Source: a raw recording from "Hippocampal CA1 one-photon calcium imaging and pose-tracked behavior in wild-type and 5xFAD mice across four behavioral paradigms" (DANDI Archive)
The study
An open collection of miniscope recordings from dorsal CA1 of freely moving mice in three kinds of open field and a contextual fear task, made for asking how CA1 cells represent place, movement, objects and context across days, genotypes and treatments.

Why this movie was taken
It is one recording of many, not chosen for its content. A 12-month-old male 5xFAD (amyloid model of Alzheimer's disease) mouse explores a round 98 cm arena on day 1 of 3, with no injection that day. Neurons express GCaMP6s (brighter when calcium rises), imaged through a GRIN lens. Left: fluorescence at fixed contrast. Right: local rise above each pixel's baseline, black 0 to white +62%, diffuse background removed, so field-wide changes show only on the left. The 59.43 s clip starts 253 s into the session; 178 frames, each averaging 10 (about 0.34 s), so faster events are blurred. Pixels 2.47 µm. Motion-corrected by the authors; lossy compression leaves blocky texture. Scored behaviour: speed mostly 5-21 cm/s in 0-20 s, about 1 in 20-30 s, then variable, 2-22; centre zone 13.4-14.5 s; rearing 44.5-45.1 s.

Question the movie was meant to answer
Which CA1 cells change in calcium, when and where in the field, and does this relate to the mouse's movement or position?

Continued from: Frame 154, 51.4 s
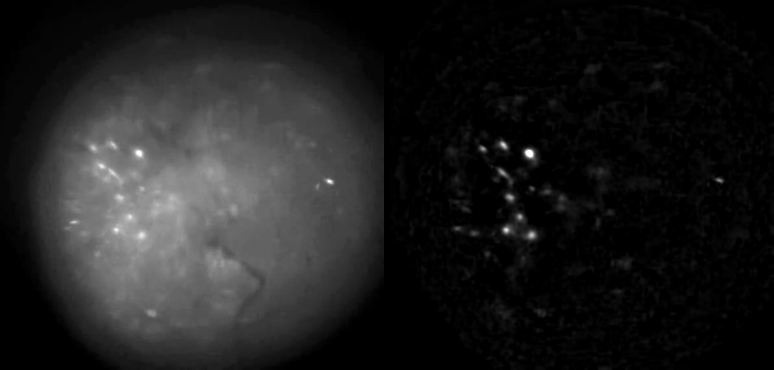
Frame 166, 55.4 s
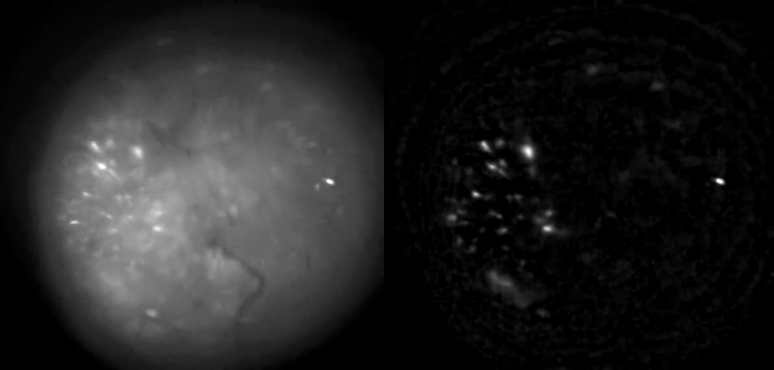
CA1 passes strong bursts through three cells in turn, then re-engages one that had fallen quiet. The upper member of the upper pair exceeds display range by 51.7 s with a tapering extension, probably its dendrite. The lower member, on that extension, stands out only by 52.7 s; its separate history makes a second neuron more likely than delayed dendritic calcium. This is again close to a departure from the wall (52.3-54.4 s), as at 11 and 30-31 s. As this group declines, a mid-field cell flares by 53.4 s, then an inner, lower one by 54.7 s with a faint process.

The cell that burst at 49.0 s dims steadily until 54.7 s, as calcium clearance predicts, then brightens again with a wider, softer outline: probably renewed spiking, perhaps joined by a deeper cell. The isolated cell strengthens from about 54.1 s, as the mouse averages about 22 cm/s, one of its fastest stretches.

The mid-field cell fades in steps over more than a second, as a calcium tail would. The small spots emerging at 54.7 s and a broad lower patch at 55.4 s are less certain, because arcs appear near the lens rim, but fixed landmarks in the tissue hardly change. Inner-arena place, speed and internal sequences all remain possible for different cells.

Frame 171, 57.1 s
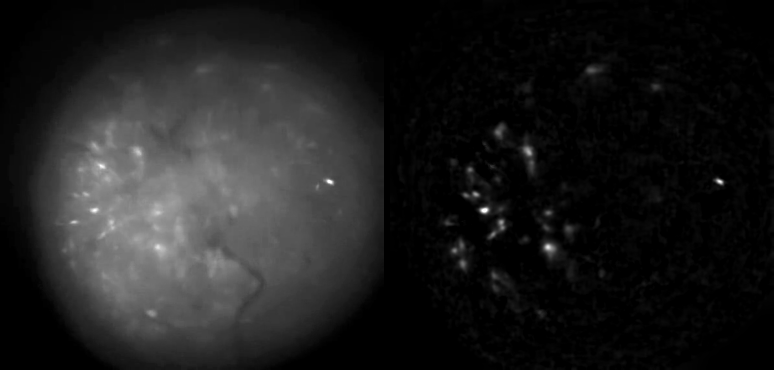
CA1 shifts activity from the re-engaged inner cell to a cluster near the edge, then to a cell further inward. The re-engaged cell brightens until about 55.7 s, confirming renewed spiking, then dims. The process below it stays visible as the core fades, so slender neurites do not always clear first here; part of it may belong to another neuron.

Meanwhile older edge spots fade, and a forked, beaded element, probably neurites, emerges at 56.4 s. A compact cell beside it goes from near baseline past display range by 56.7 s, as expected from a fresh burst. At 57.1 s another cell jumps just below the inner one that burst at 54.7 s, although the rim arcs vanish in the same frame, so slight displacement may contribute.

The broad lower patch resolves into two strands and fades gradually, which favours real calcium in neurites over a brief shift. The isolated cell stays raised throughout, while others hand over.

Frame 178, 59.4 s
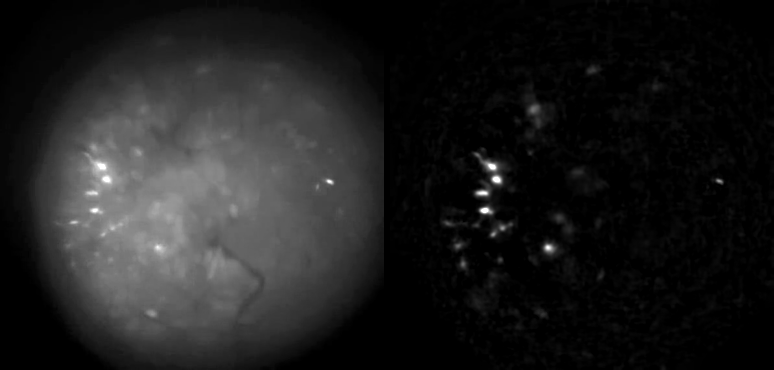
CA1 ends the clip with a shared burst in a row of cells near the edge. Between 57.8 and 58.4 s four compact sites reach or approach the top of the display range together: three from near or modestly above baseline, and the fourth, the cell that burst at 56.7 s, after partly dimming. The topmost is the lower member of the upper pair, with a thin process that may be its dendrite; the next is the compact spot that appeared just below it at 46.0 s. The pair's upper member stays silent, so this is not the pair firing again and supports separate cells.

The row is instead a return of the set active at 46-47.5 s. Those sites, the beaded element and the weak lower edge spots light up in nearly the same arrangement about 12 s later. The mouse was at or near the wall and running fast then, and is by the wall at about 14-15 cm/s now. Recurrence during running fits a shared place drive better than a ripple, though the path is not given. Slow shrinkage through 59.4 s fits calcium clearance, perhaps with some continued spiking.

The re-engaged cell and its process fade by 58.4 s. The inner cell that jumped at 57.1 s strengthens by 58.1-58.4 s, supporting a real burst. The isolated cell dims from about 57.4 s as the mouse slows from its fastest stretch. Across the clip, movement alone does not explain which cells fire; place tuning needs tracked position and repeated visits.

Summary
From other work, CA1 pyramidal cells combine entorhinal and CA3 input under local inhibition. Bursts admit calcium, which GCaMP6s reports with a slow tail. Here, small groups took turns being active, mostly on one side of the field, and some groups came back.

- Run (0-20 s): Bursts passed between neighbours by the wall (0.7-10.7 s). Two upper sites then stayed active from about 11 to 17 s, while the mouse was mostly off the wall.
- Stillness (20-30 s): Activity thinned and the whole field's glow fell by about 17%. One lower cell fired repeatedly (20.5 s, 24.2 s), and several sites lit briefly together at 22.8 s.
- Moving again (from 30 s): The upper pair's upper cell burst at 30.2 s, and both fired at 35.6 s. A shared response at 37.9 s repeated the set seen at 7.1-7.7 s. Four edge sites ended the clip together (57.8-59.4 s), repeating the set of 46-47.5 s.

The isolated cell was bright in the run, dimmed slowly through stillness, stayed low during slow movement and returned with faster running from 43.3 s. Fixed landmarks held their contrast, so focus shifts explain little of this.

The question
Largely answered for when and where, partly for movement, and only suggestively for position. Compare 7.4 with 38.6 s and 47.3 with 59.1 s. The compact spots are probably somata, but overlapping neurites blur cell identity.

Movement: the diffuse glow follows speed closely (rank correlation about 0.9 over 2-s bins). The isolated cell follows it less tightly (about 0.6, or 0.8 after 30 s), with one still period, so chance is not excluded. Different cells fired during continuous running, so movement alone does not select them. Rearing is unresolved: the edge cell (44.0-44.3 s) and the isolated cell (43.3 s) rose before it.

Position: only coarse zones are scored. The upper pair's upper member averages about twice as much signal off the wall as when moving by it, and strong bursts began near the departures at 11, 30.9 and 52.3 s. Sets that recur fit repeated places. Neither proves place tuning without the path.

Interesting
1. *Whole sets of cells recur.* The arrangement at 46-47.5 s returns at 58-59.4 s, and that at 7.4 s at 38.6 s, more alike than when site traces were shifted at random. Shared place is the likely reason; an internally generated sequence is possible. Confidence is high for the recurrence, moderate for place. Test by aligning to the tracked path over the session.

2. *The isolated cell is bright, sustained and speed-following.* It could be an interneuron, since the CAG promoter is not specific to pyramidal cells and many CA1 interneurons follow speed [PMC10808551], or a pyramidal cell with high indicator. It is still there the next day, when its link to speed was weak under MK-801. Its brightness is certain, its identity is not. The other bright spot, low in the field, is not fixed either: it dims in stillness, so pure autofluorescence is unlikely. Test with interneuron markers in histology and further untreated sessions.

3. *Activity is strongly one-sided.* The same side is active the next day, and a wild-type recording is also one-sided, on the other half of its field. Uneven expression or lens tilt is therefore likelier than an amyloid effect. Elongated "dendrites" near the edge could partly be lens aberration. Confidence is high for the asymmetry, low for its cause. Test by refocusing, then counting cells, GCaMP and plaques in histology.

